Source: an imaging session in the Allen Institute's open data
# Same picture, different neurons: visual cortex in a mouse that quit its task and kept running

This mouse worked for less than nine minutes. She then ignored the task and went on running while the same eight photographs flashed in front of her. Her primary visual cortex still identified each picture and still signalled when one replaced another, but it did so with a partly different cast of neurons. Nearly half of the strong early responses all but vanished, and neurons that had ignored a picture began to answer it.

On average this looks like slow drift. Flash by flash, much of it consists of jumps, in which hundreds of neurons switch together in under a second and can switch back. Unmeasured eye movements may be the cause. The session also revealed a thin band of unusually fast neurons, and one cell that erupted for half a minute at a time, largely on its own schedule.

## The circuit and the experiment

Primary visual cortex receives the eye's signals through the thalamus. They arrive mainly in the middle layers and spread upward and downward, where they mix with local inhibition and with signals about movement and arousal. Each neuron responds to particular patterns in a small part of the visual field, so a photograph activates a small, characteristic subset of cells.

The mouse, a five-month-old female, ran head-fixed on a disc. She carried the calcium indicator jGCaMP8s in the cell bodies of excitatory and inhibitory neurons alike, so the two classes cannot be told apart here. A two-photon microscope followed 4,038 cell bodies about 9.5 times per second. They lay in eight planes of one column 400 µm wide, at nominal depths of 45 to 320 µm. Activity is given as the percentage change in a cell's fluorescence (ΔF/F), an indirect measure of firing.

The session belongs to an early training stage with natural pictures. A picture appeared for 250 ms every 750 ms and repeated until another took its place. Licking after the change earned water. Five minutes of grey screen came before and after the hour-long task, and ten repeats of a short film ended the session.

The mouse evidently knew the rule. In the first 8.6 minutes she caught 26 of 46 changes, braking almost to a halt to drink, and licked at only 2% of comparable repeats. She caught none of the remaining 296. She was not drowsy: she was moving for 92% of the session, at a median of 50 cm/s.

The basic visual responses were conventional. At least one picture excited 67% of neurons by 10% ΔF/F or more, and 61% of those answered only one or two pictures. The film drove 89% repeatably.

## 1. Pictures change their neurons within half an hour

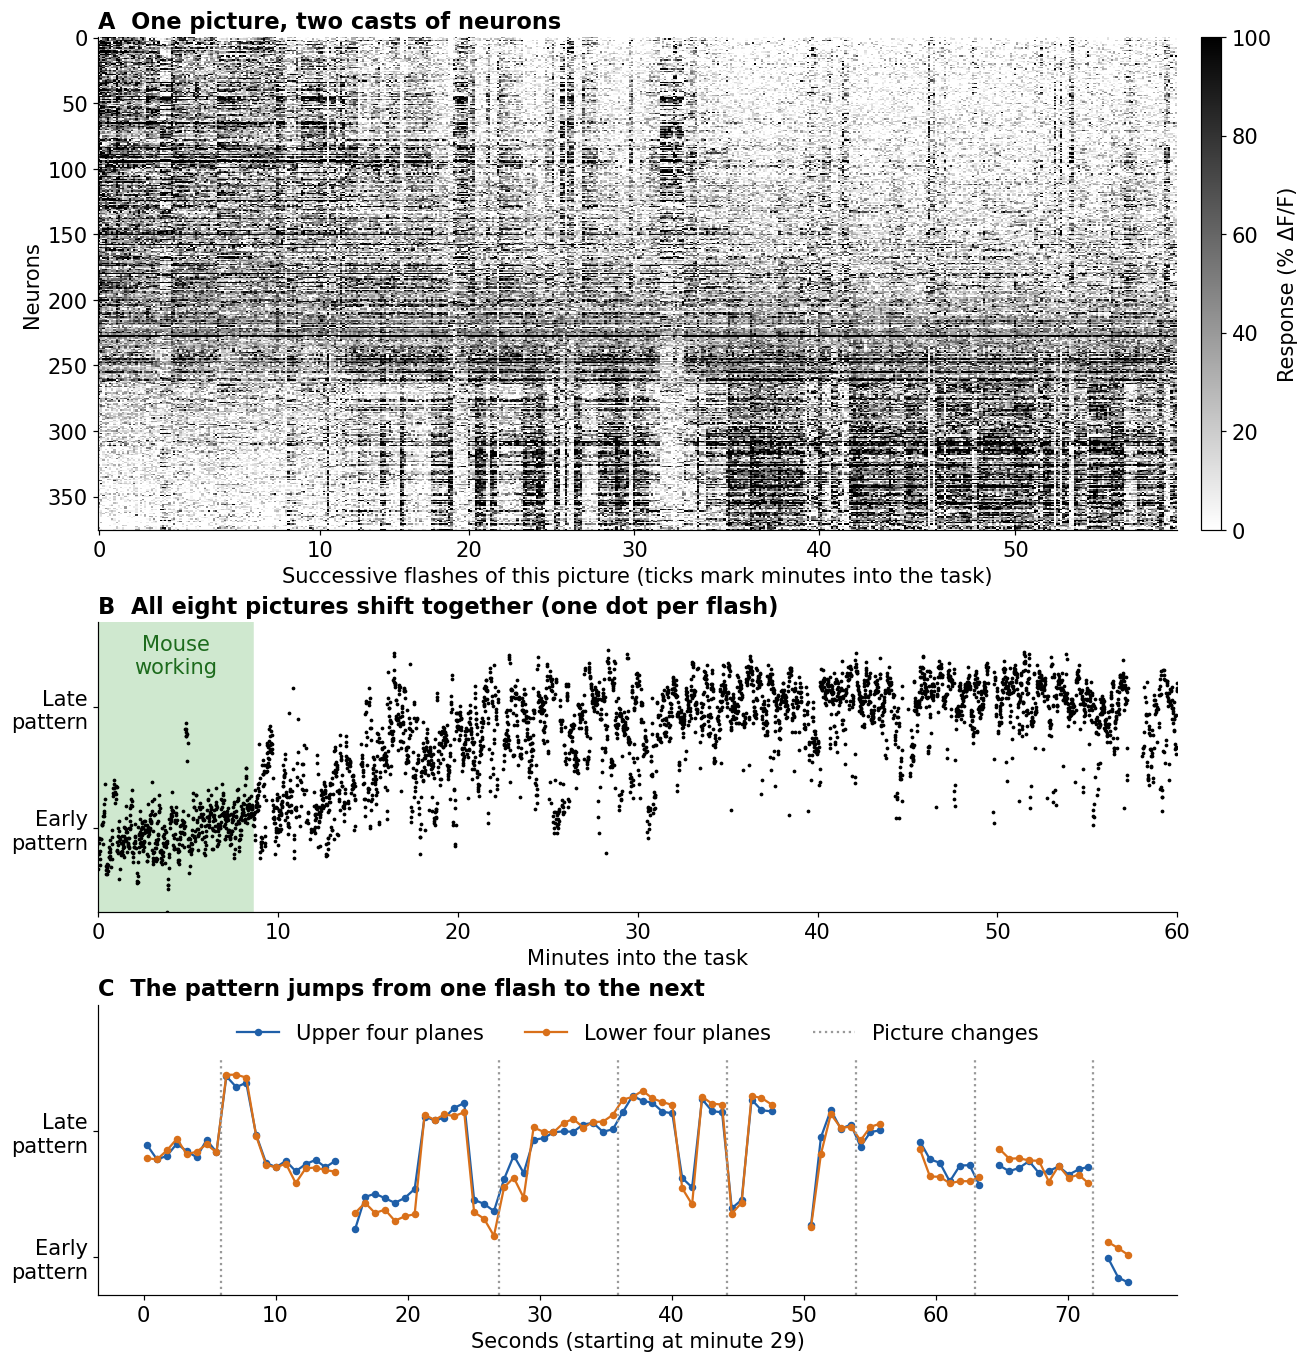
Panel A shows the neurons that responded strongly to one picture with marked turnover, ordered by whether they preferred the early or the late part of the task. Here "early" means the working period and "late" means the last half hour, using only flashes seen while running.

Across all eight pictures, 49% of strong early responses (above 30% ΔF/F) later shrank to less than a third of their size. Only 4% shrank that much between separate sets of early trials. The average response fell by about a third, partly because activity between flashes rose. But the cortex was doing more than fading: 33% of strong late responses had grown at least threefold. Among strongly driven neurons, 59% changed their favourite picture, against 20% between sets of early trials. The population's pattern for a given picture correlated at 0.90 within the early period and at only 0.56 between early and late.

The shift was about halfway complete by minute 15 and levelled off after minute 33 (panel B). The cells had not slipped out of focus, since the planes moved less than 1 µm between the start and end of the session. Nor had they become unresponsive. Of 728 neurons that lost a response to one picture, 59% strengthened their response to another, and 96% later followed the film. The difference remained when running speed was matched, when licking was excluded, and in fluorescence uncorrected for the glow of surrounding tissue.

The population as a whole kept the message. A simple readout trained on the early period named the picture on 97% of late flashes. Small groups fared worse: 100 random neurons scored 98% on unseen early flashes and 72% on late ones. A downstream area could therefore ride out the turnover, provided it listened to enough cells.

## 2. The turnover comes in reversible jumps

Each flash can be placed on a scale running from the early pattern to the late one. Between successive flashes of the same picture, the population typically moved 5% of that distance. But on 157 occasions after the mouse quit, about four per minute of running, it leapt more than 40% (panel C shows an especially busy stretch). Such leaps made up 5.5% of steps after she quit and 0.8% while she worked.

The whole column jumped together. Separate neurons in the upper and lower four planes agreed on the position with a correlation of 0.95. The position also tended to survive a change of picture, although largely different cells then had to express it (correlation 0.57 with slow trends and speed removed; chance lies within ±0.12).

The old responses were still available. On about 2% of late flashes the upper planes returned to the early pattern, and lower-plane responses that had fallen from 49% to 5% ΔF/F then came back to 35%. The newly acquired responses disappeared at the same moments. Lasting rewiring of synapses can hardly explain a change that is undone within a second. Nor were there just two states: 14% of strong responses peaked at intermediate positions, as though the cells were tuned to some continuous quantity.

My best guess is that this quantity is the direction of gaze. Head-fixed mice make abrupt eye movements, nearly all horizontal and averaging about 7° (King and colleagues, 2023). A shift of that size would put a different part of the photograph in front of each neuron. If the mouse held one eye position while working and came to favour another afterwards, both the jumps and the slow trend would follow. Fittingly, the cortex treated a jump somewhat like a new picture. After an isolated jump, responses in the upper planes rose by about 30% for one flash. A readout of picture changes was fooled by 31% of jumps against 2% of other repeats.

No eye measurements were available, and two indirect checks did not confirm the idea. A displaced picture should displace its map of activity across the cortex, but neighbouring cells responded too differently for such a shift to be measured. The diffuse background signal only hinted at one. Cells that lost a response to a picture's appearance also did not gain one to its disappearance, as they might if light and dark regions had traded places.

An internal switch of state therefore remains possible. Jumps toward the late pattern tended to accompany speeding up, although half of all jumps came with a speed change under 5 cm/s. Other work shows that behavioural variability accounts for a part of what is called representational drift (Sadeh and Clopath, 2022). This mouse quit only once, so the session cannot show that quitting caused the shift.

## 3. A thin band of neurons marks beginnings and endings

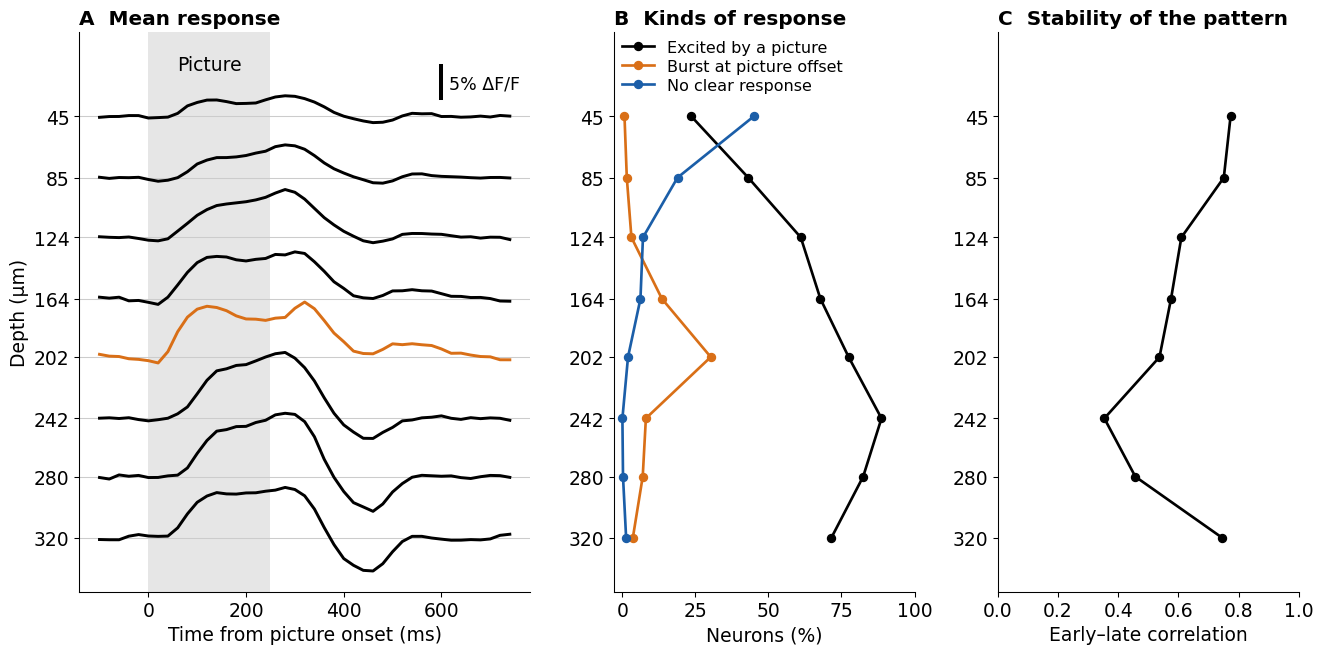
Neurons at 202 µm behaved differently from those only 40 µm below. Their average response had two peaks, one after the picture appeared and one after it vanished (panel A). Strongly driven cells there reached half their peak about 70 ms after onset, compared with 95 ms at 124 µm and 100 ms at 242 µm. Cells at 164 and 320 µm fell in between, at 80–85 ms.

At 202 µm, 30% of neurons gave a fresh burst when a picture disappeared. The figure was 13% at 164 µm, 8% at 242 µm and 3% or less in the three shallowest planes (panel B). The band was present both early and late in the task. Only about one offset burst in eight followed a picture that had also excited the cell at onset, although 74% of these cells had an onset response to some picture. This is what a neuron sensitive to the sign of contrast should do, because removing a dark patch is, locally, much like adding a bright one.

Neurons below the band sustained or built up their response throughout the flash and then fell quiet. Between 242 and 320 µm, 30–52% of cells dropped clearly below their pre-flash level after at least one picture, against 9–15% higher up. The trough came about 200 ms after the picture ended. Inhibition triggered by the offset burst is a plausible cause.

The turnover also depended on depth (panel C). Early and late patterns correlated at only 0.36 at 242 µm, just below the band, but at about 0.75 in the two shallowest planes and the deepest one.

Fast, contrast-sensitive responses are known hallmarks of direct thalamic input. My guess is that the middle planes sample the input zone, layer 4, where cells care exactly where an edge falls, while cells above and below pool over positions. A depth of 202 µm would usually be assigned to layer 2/3, but the nominal depths may understate the true position. Cell bodies looked small and crowded at 202–242 µm, as in layer 4, and larger and sparser at 320 µm, as in layer 5. The layers were not verified by histology.

## 4. The change signal outlives the behaviour

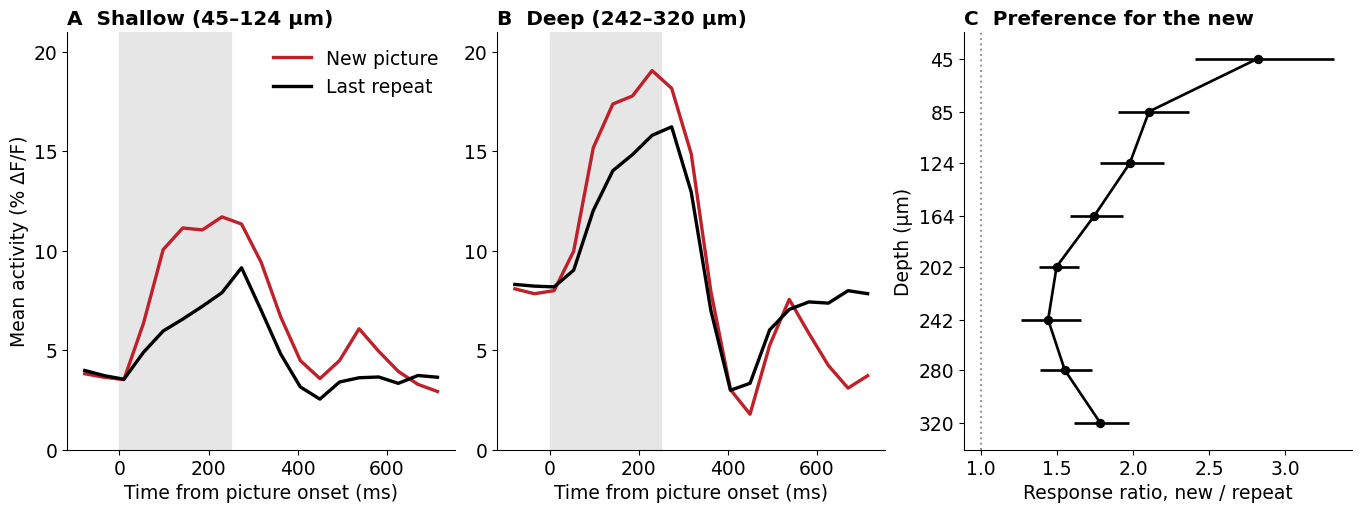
Long after the mouse stopped responding, a changed picture evoked 1.7 times the response of the preceding repeat. Sham changes, in which the picture stayed the same, gave no reliable increase. The extra activity was similar whether she was working or not, at 3–4% ΔF/F averaged over all neurons. On single flashes that she ignored, the population distinguished change from repeat with 92% accuracy in held-out trials. While she worked, caught changes evoked about 15% more activity than missed ones, a difference too uncertain to trust with so few trials. Her failure to lick was evidently not a failure of this cortex to register the change.

Shallow neurons favoured changes most. The ratio was 2.8 at 45 µm, 2.1 at 85 µm and 1.4 at 242 µm, rising again to 1.8 at 320 µm (panel C; bars are 95% intervals). The absolute increment was similar throughout, 2.6–3.8% ΔF/F. The surface stands out because its neurons respond so little to repeats. The likely mechanism is adaptation: pathways weaken with repeated use, and a different picture recruits rested ones. Weakening that accumulates over successive synapses would leave the input zone least affected.

Deep neurons carried a second, later signal. After a change they rebounded briefly, and then their activity at the end of the grey gap fell from its usual 7.8% to 3.8% ΔF/F (panel B). This happened even when running speed held steady. A change thus left its mark for at least 750 ms, perhaps through slow inhibition recruited by the larger response.

## 5. Running pushes individual neurons in opposite directions

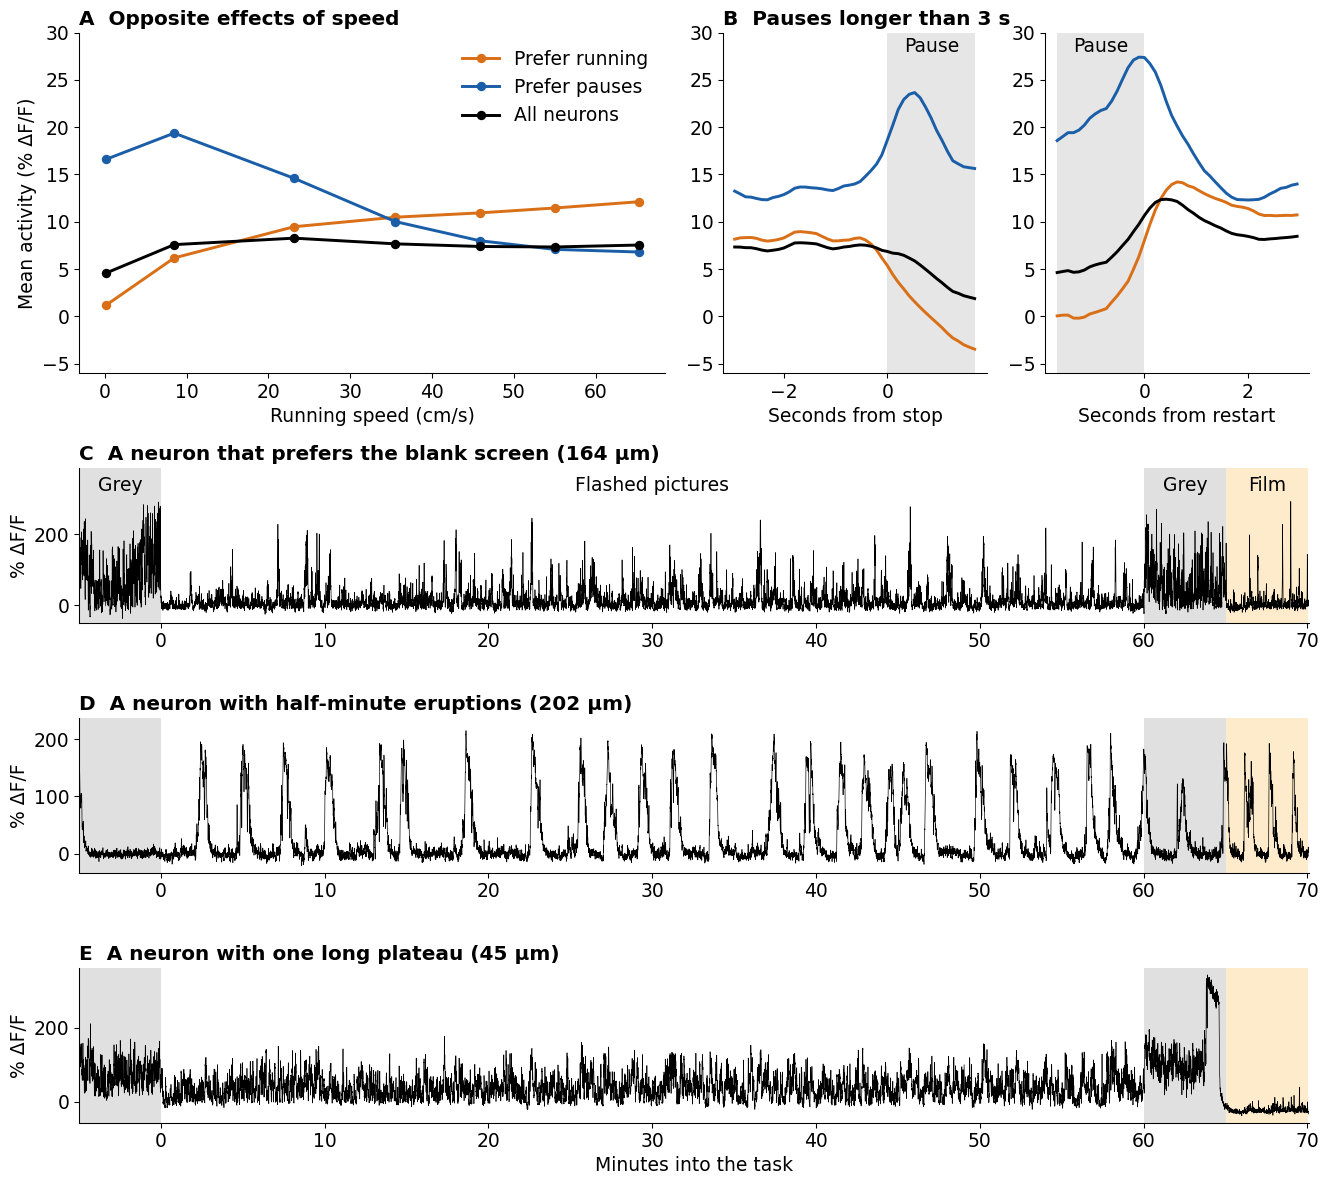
Running is known to amplify visual responses in mice, and here the average response was 1.8 times larger during running than during pauses. Individual cells disagreed, however. Running raised overall activity in 45% of neurons and lowered it in 12%, where chance would give about 1% in total. Each cell's preference was stable between the two halves of the idle period (correlation 0.83), even while picture preferences were shifting. Running-preferring cells were commonest at 242 µm, where they made up 65%.

The population average hides most of this. It rose from under 5% ΔF/F at a standstill to about 8% at a slow walk, then barely changed up to 65 cm/s (panel A). Between that walk and top speed, in trials not used to classify them, running-preferring cells rose from 6% to 12% ΔF/F, while pause-preferring cells fell from 19% to 7%. Once the mouse was moving, speed changed which neurons were active while leaving the total nearly constant.

The pause-preferring cells were not simply reporting rest. Pauses typically lasted only two seconds, but in the 20 that exceeded three seconds these cells peaked twice, once as the mouse stopped and again as she set off (panel B). They may signal transitions in movement.

Shifts of gaze could contribute to these effects. However, cells kept similar preferences in front of a blank screen (correlation 0.61, from only ten seconds of near-stillness), which suggests a non-visual input. Arousal signals and the release of excitatory cells from inhibition, both known to accompany running, are the likely sources.

## 6. Unresponsive neurons are few and shallow

Only 278 neurons, or 7%, were neither clearly excited nor clearly suppressed during any picture and also failed to follow the film. They made up nearly half of the cells at 45 µm and 20% at 85 µm, but just 4 of the 1,492 cells at 242 µm and below. Poorer visibility at depth would predict the opposite. A similar rise of responsiveness with depth has been reported with gratings (O'Herron and colleagues, 2020). The sparse top plane, with only 140 cells, probably includes layer 1, whose neurons are almost all inhibitory.

The unresponsive cells were quiet, with a median of 17 large calcium transients in the session against 161 in the others. They were also dimmer, which could reflect weak labelling or simply low activity. Still, over a third were modulated by running. Nearly all carried a faint trace of the stimuli, possibly borrowed from neighbours or from stray screen light, and only a handful failed every test of visual influence. Many may be selective cells whose preferred pattern was never shown. Neurons that never lit up may have been missed altogether.

## 7. A few neurons follow other rules

Some neurons preferred an empty screen. A group of 149 cells (3.7%) was clearly more active in both grey periods than in the neighbouring minutes of the task. The most extreme averaged 79% and 59% ΔF/F on grey and 15% during the pictures (panel C). Seventy percent of the group also preferred running. That combination resembles the known behaviour of VIP inhibitory neurons, although nothing here establishes their type.

The strangest cell, at 202 µm, erupted 31 times (panel D). Each episode nearly tripled its fluorescence and lasted about 35 seconds. Episodes began a median of 130 seconds apart and never less than 52. They started during seven different pictures, the grey screen and the film. The surrounding tissue did not follow, and no other neuron correlated with this one above about 0.25. Episodes did tend to follow a slowdown: speed in the preceding ten seconds averaged 34 cm/s, against 45 at random times.

A cell at 45 µm did something similar just once. After nearly four minutes of raised activity in the final grey period, it rose abruptly to a plateau and held it for 48 seconds. It then stayed almost silent for the remaining five minutes, although the film may have suppressed it (panel E).

Neurogliaform cells, a type of inhibitory neuron, can enter self-sustained "barrage" firing after a few hundred spikes, and in slices of olfactory cortex a barrage lasts about 36 seconds (Suzuki and colleagues, 2014). The resemblance is suggestive, but calcium released from internal stores could look the same, as could injury in the case of the single plateau.

## What the session shows

In this one column of one mouse, the identity of a picture and the fact that it had changed remained readable for an hour, whether or not the animal used them. Which neurons carried that information depended on depth, on running speed and on an unmeasured variable, possibly gaze, that could flip between two flashes. Comparing only the first and last minutes would have suggested that the neurons had relearned their preferences. Their sudden returns show that the original responses were largely still there.

